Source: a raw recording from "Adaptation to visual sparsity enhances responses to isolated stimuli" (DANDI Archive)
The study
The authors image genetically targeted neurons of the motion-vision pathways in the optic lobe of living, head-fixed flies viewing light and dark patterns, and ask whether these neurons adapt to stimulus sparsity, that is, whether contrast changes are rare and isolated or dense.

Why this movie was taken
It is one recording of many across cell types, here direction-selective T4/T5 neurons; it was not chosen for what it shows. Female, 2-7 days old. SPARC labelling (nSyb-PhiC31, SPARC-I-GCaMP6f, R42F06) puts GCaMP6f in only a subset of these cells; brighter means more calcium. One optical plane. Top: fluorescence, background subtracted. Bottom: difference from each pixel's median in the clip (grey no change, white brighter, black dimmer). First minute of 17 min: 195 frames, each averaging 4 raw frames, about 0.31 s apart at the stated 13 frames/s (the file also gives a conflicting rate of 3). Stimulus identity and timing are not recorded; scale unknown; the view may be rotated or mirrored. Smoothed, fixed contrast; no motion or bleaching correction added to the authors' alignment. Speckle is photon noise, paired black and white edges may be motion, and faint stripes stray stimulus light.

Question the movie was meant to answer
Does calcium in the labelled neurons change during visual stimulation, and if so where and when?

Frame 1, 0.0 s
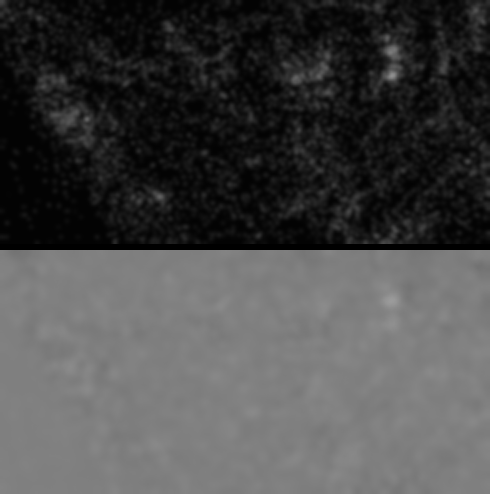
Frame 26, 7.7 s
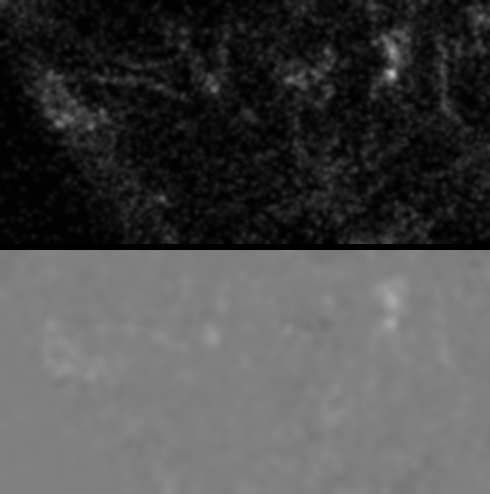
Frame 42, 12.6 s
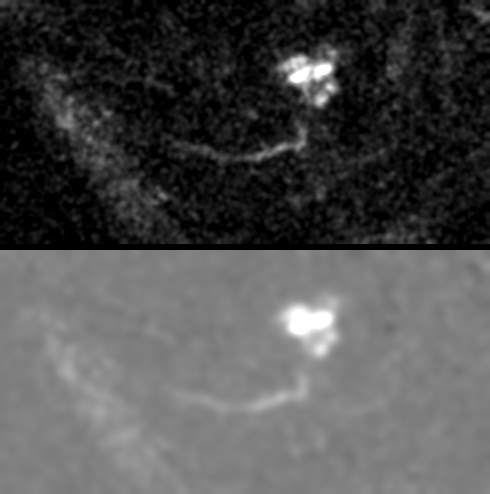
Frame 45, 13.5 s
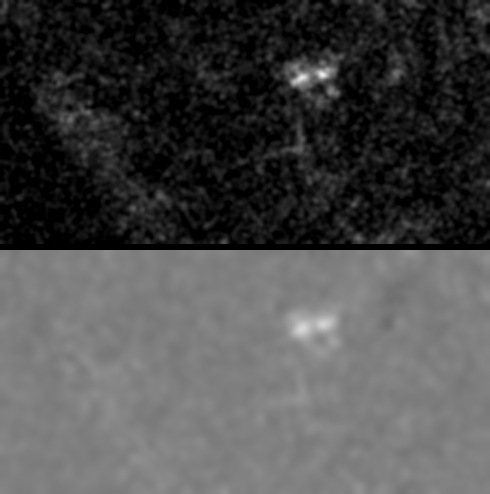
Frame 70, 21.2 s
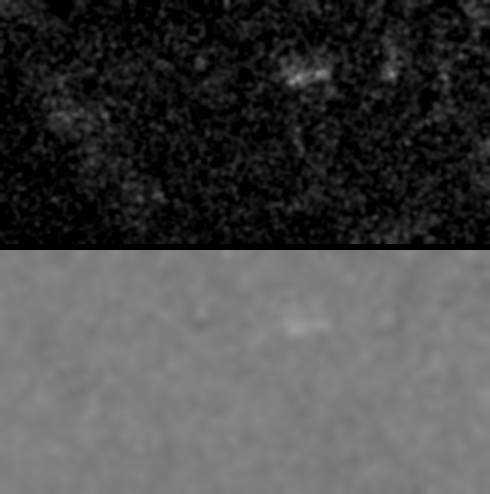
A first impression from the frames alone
Background grain seems to alternate in blocks of roughly 10-14 s and might be a hidden record of the stimulus. In the sampled fluorescence frames the background looks smoother and hazier at about 0-8 s, 24-33 s and 49-58 s. It looks coarser, with black gaps, at about 10-22 s, 34-47 s and again at 59.7 s. If real, the switches are about 24-25 s apart. Background subtraction removes a mean offset but not the photon noise that stimulus light adds, so the grain could report screen luminance or stimulus epoch although no timing was saved. The two long quiet spells (about 15-19 and 40-45 s) both fall inside coarse blocks, while much of the thin-neurite activity falls inside smooth ones. Part of that second match could be better visibility of faint processes when noise is low. The grain was judged by eye from contact sheets; the link to the stimulus is inference.

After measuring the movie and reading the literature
Image noise betrays a slowly changing stray light
In this one fly-brain movie the background speckle rises and falls smoothly about every 24 seconds because extra light, probably from the stimulus screen, reaches the detector, and the labelled motion-vision cells are active mainly while that light is changing.

The deciding tests could not be run: there is no stimulus log and no raw image before background subtraction. The effect appears in 1 of 6 movies.

T4 and T5 cells in the fly's optic lobe signal moving brightening and dimming edges respectively. The first reader saw the background grain alternate and wondered whether it recorded the stimulus. The grain does change: outside the tissue its SD rises from about 2.3 to 8-9 raw units at the times given, with a period near 24 s. It ramps over about 6 s, with three rises and two falls, rather than switching. The abrupt black gaps are partly display clipping.

The cause looks like added light. The extra variance is about equal in empty background and in much brighter neuropil, in both bright blocks; higher laser power or gain would scale with brightness. Photon-like spots double in number. The clipped panel shows a mild brightness dependence, which I attribute to clipping. Averaging four raw frames, smoothing and subtracting a scalar apply alike throughout and cannot make a 24 s cycle. Residual motion is about a quarter of a pixel and barely related to the noise, though resampling by the authors' alignment cannot be checked directly.

That the light is the stimulus display is inferred. Labelled neurons are active in 5 of 5 ramps, 55 of 86 frames, and in 0 of 48 bright-plateau frames. The correlation with rate of change (0.62) exceeded all 5000 phase-randomised surrogates. Against this, 8 of 61 dark-plateau frames are active, near 0-2 s and 27-31 s, and 6 of 24 component peaks fall in dark blocks. Activity therefore goes with change more than with level, but not exclusively. Terminals peak at different moments within a ramp, suggesting an edge crossing the visual field; a slow full-field change remains possible. Individual ON or OFF preference is not established.

The modulation is absent in five other movies; that is informative in three, where an injected one was recovered. One Mi1 movie has noise tied to calcium, but its excess scales with brightness, so it is cell light.

The record warns of stray stimulus light but reports no noise modulation; the paper was not available. Stray stimulus light is a recognised nuisance (PMC9041195; PMC7515906), and another T4/T5 study begins recordings with moving ON and OFF edges (PMC13211874). What remains is a practical point: in this recording, noise left after subtraction still carries a slow luminance trace. It is an instrumental effect, not new biology.

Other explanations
1) Slow full-field luminance change: about 28%. Components peak at different times within ramp 1 (8.0, 8.9, 10.2, 12.9 s), which favours edges, but thresholds and cell kinetics could also spread them; not decisive. 2) Laser power or multiplicative gain: <3%, excess does not scale with F. 3) Clipping, rescaling, background subtraction: <2% as sole cause; a scalar offset cannot change SD and the linear panel shows the effect. 4) Tissue drift with sub-pixel resampling by the alignment: about 2%; residual shift SD 0.24-0.26 px and correlation with variance -0.13 to -0.20; the alignment's own applied shifts are not available. Noise spatial correlation does differ between states (lag 1: 0.91 high, 0.80 low), but 8-bit quantisation of the low state confounds this. 5) Room light or detector dark counts: about 6-8%; would not predict activity on ramps. 6) Cell fluorescence: rejected here, since noise is highest when cells are quietest; it is the likely cause in other6, where the excess rises 63 to 781 with pixel brightness. 7) Reader's link of activity to smooth blocks: not supported; smooth blocks have 8 of 61 active frames, ramps 55 of 86.

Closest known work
Nearest for the cause: PMC9041195 (opened): stimulation light interferes with two-photon detection and gives image artefacts. Same: stray stimulus light in the detector. Differs: treated as something to eliminate. PMC7515906 (opened): fly two-photon rig, in-band stimulus light makes an artefact and is filtered. Nearest for the stimulus: PMC13211874 (opened): T4/T5 recordings 'always started by showing ON and OFF edges moving into four directions', 20 deg/s; another study. PMC5582866 (opened): T4 ON, T5 OFF. PMC8371135 (opened): T5 circuit, 482/18-filtered display, saved timestamps. PMC4299654 (opened) and PMC9450563 (opened): nothing relevant in the passages returned. Left as new: only the use of noise left after background subtraction as a luminance clock for a file with no stimulus log; not found in checks, a title-and-abstract search only.

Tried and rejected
Laser or gain change. Clipping as sole cause. Noise level as a correlate of activity (r -0.20). Row or column stripes as a display signature: none found (row ratio 0.175 vs 0.192), so no positive optical fingerprint of the display. Residual motion. other6 as a replicate. On the clipped panel the additive test gave an excess that grows mildly with brightness (141 to 194), against my reading at face value; I attribute it to clipping of dark pixels because the unclipped panel is flat or falls. Resting structure looks 8-15% dimmer in bright frames (slopes 0.92, 0.85), unexplained (possibly lower activity there). Checks failed on coding errors; rerun as 20 and 29.

